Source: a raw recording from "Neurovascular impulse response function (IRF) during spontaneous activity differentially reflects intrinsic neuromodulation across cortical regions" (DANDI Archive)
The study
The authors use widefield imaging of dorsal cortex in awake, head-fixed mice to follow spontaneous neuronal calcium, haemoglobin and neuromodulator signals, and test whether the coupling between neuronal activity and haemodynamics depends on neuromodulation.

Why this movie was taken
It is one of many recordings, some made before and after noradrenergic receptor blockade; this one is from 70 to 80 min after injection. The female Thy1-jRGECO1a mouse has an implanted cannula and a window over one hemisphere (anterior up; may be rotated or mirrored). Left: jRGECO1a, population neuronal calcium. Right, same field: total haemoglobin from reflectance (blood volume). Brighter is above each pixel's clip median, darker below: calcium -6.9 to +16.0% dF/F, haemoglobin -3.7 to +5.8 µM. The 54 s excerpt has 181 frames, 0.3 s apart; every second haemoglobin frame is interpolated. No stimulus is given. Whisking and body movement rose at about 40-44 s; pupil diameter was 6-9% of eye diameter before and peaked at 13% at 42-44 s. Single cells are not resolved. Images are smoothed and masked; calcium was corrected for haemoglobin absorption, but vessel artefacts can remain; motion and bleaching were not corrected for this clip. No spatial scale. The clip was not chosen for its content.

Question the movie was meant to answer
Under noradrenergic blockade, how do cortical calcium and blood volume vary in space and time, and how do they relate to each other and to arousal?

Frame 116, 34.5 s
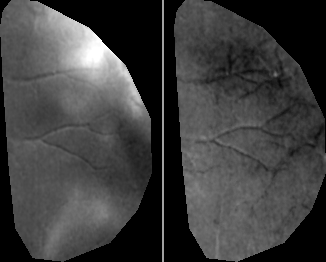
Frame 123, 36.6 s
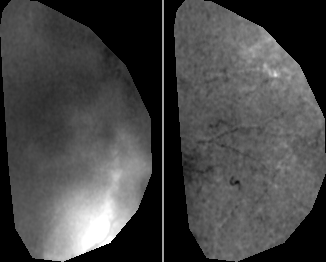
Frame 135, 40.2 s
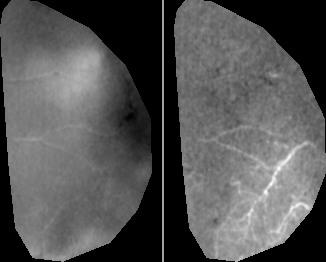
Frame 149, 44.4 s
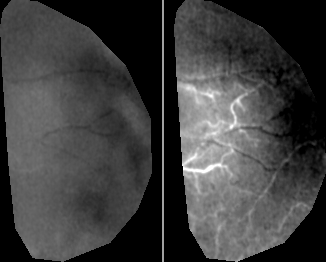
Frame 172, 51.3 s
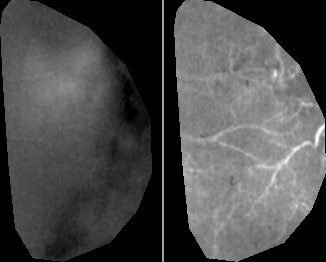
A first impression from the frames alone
Frontal cortex loses blood volume after its own neurons activate around movement. Seen in frames: frontal-central calcium steps up at 39.9-40.2 s and stays high at 41.4 s, yet partly overlapping frontal tissue goes below median by 41.4 s and is clearly in deficit at 44.4-47.7 s, while central-medial arteries fill strongly. This is the opposite sign from the frontal response after the 26.7 s burst in the same animal. Established: other work during voluntary locomotion found frontal cortex neurovascularly decoupled from its activity. Inference: movement may recruit local vasoconstrictor interneurons, withdraw inflow to the medial bed, or reveal a non-adrenergic constrictor signal that survives blockade. Quiet lateral neurons could explain the lateral deficit but not the frontal one as easily.

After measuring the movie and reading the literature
Frontal cortex loses blood after movement-linked activity
When a quiet mouse given noradrenaline-receptor blockers briefly moved, neurons towards the front of its cortex became more active, but a few seconds later blood volume there fell instead of rising as its resting behaviour predicted, in both bouts seen in that mouse; a second mouse also lost frontal blood volume during movement, with less clear timing.

Three tests that the mechanism needs could not be run: sleep scoring, arteriole diameter, and an unblocked quiet-state bout in the same mouse. Cause and drug dependence are therefore untested.

The observation holds. At the 40 s movement, calcium rose about 4.5% in frontal-central cortex, and haemoglobin there then fell from +0.6 to -2.4 uM while central cortex filled. Half of the frontal pixels with calcium above 3% later fell below -1 uM. The fall is negligible at 41.4 s and deepest near 47 s, after frontal calcium has dropped below median; medial frontal tissue is largely spared.

A trough this deep also occurs at rest. The odd part is its relation to calcium: a rest kernel predicts a rise of 1.3 uM. Across 27 held-out rest blocks of matching length the worst error was -1.34; the two bouts of this mouse gave -3.35 and -3.66. The main clip's prediction extrapolates beyond resting calcium; the other clip's does not and fails equally.

Frontal deficit beyond prediction occurred in 3 of 3 large bouts under blockade (2 mice). Activation clearly preceding deficit occurred in 2 of 3, both in one mouse. In the second mouse the fall began before strong frontal activation, and a small event without frontal activation was also followed by a fall. Haemoglobin also fell short of prediction in central and lateral cortex. So frontal neurons need not cause the fall, and it is not exclusively frontal. In 0 of 2 unblocked movies was it seen, but both had other arousal levels.

Withdrawal of blood to central cortex is not supported: a movement-free burst with more central filling left frontal-central blood raised. Neural quieting may contribute but does not reach the depth, and quiet rest epochs do not reproduce it, which also weakens a drowsy-exit account. Display processing is unlikely: alternate frames, parenchyma and vessels all show it. Each clip is a 54 s excerpt with its own median, so slow baseline changes and other bouts are unseen.

The best reading remains a brief arousal lowering blood volume broadly, most in front. Constriction at microarousals and waking is published. Zhang 2019 is nearest: frontal blood volume falls or does not change in locomotion although spiking rises. The dataset description states that resting coupling fails at high arousal. What is left as new is its appearance during noradrenergic blockade, with drug efficacy unknown and the source paper unread. Averaging quiet-state movement onsets over all runs before and after injection would decide it.

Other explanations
1. Neural quieting after the bout (20% as main cause). For: frontal calcium falls below median; burst-envelope or lateral-calcium models predict lower HbT (FC -0.13 to -0.17 main, -0.95 to -0.96 in rec_16137833). Against: none reached observed -2.02 and -3.45; quiet rest epochs do not reproduce it.
2. Kernel not transferable: nonlinear or state-dependent coupling, or extrapolation (10% as whole explanation). For: 70% of scored main frames extrapolate; resting fit is modest (R2 0.12-0.43 for FC calcium-only models). Against: no extrapolation in the scored frames of rec_16137833, same failure. It explains a missed prediction, not why HbT falls.
3. Blood diverted to central cortex or surround constriction (10%). For: deficit rings the filled centre. Against: movement-free burst at 11.7-15.6 s had similar central calcium (+6.4 vs +8.0%), more central filling (+4.6 vs +2.3 uM) and FC HbT +0.99; in the second mouse frontal HbT fell without central filling. Far frontal tissue did dip slightly (-0.33).
4. Chance phase of slow blood-volume oscillation (5-10%). For: lateral HbT had just peaked; similar maps occur at rest (r 0.88-0.91). Against: same phase in two bouts; residuals over twice the held-out worst.
5. Motion, clipping, interpolation, median subtraction or calcium-correction artefact (under 5%): checks. Scatter from central cortex may inflate frontal calcium, though the frontal focus appears first.
6. Incomplete noradrenergic blockade: cannot be tested here and is compatible with the best explanation.

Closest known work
Nearest: PMC6893036 (Zhang 2019; opened). Awake mice: locomotion raises gamma power and spiking in frontal cortex while blood volume and flow there fall slightly or do not change, and forelimb/hindlimb cortex fills. Same: frontal activation with less blood, somatomotor filling. Differs: locomotion bouts, neural and optical data from separate mice, no central noradrenergic blockade (atenolol, which does not cross the blood-brain barrier, left the response unchanged). New here: same-pixel calcium and HbT, and occurrence during noradrenergic blockade.
PMC9941497 (Bojarskaite 2023; opened): arterioles constrict at microarousals and awakening; two-photon, no calcium map, no blockade.
PMC7758068 (Turner 2020; opened): blood volume higher in sleep, rapid constriction on waking; somatosensory cortex.
PMC10352318 (neonatal mice, arousal transitions mask coupling; abstract only).

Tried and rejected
Kernels with calcium alone, signed parts, burst envelope, high-passed amplitude, added central or lateral calcium, and added central and lateral envelopes: none predicted the depth in either bout. Steal or surround: not supported by the movement-free central burst. Motion, clipping, interpolation: not supported. Local quieting at rest as a trigger: not supported. Frontal-only failure: rejected, since observed values lie below prediction in central and lateral cortex too. Uniqueness by depth or pattern: rejected. Ranking 3 s calcium events in the front-active block: movement ranked first in main and second in rec_16137833, with the lowest HbT 4-7 s later among the listed events (-1.69, -3.07), but some rest events also preceded falls (-0.51, -1.73, -2.35), so resting coupling is loose. Same-mouse baseline as a clean control: rejected, the animal moved throughout.

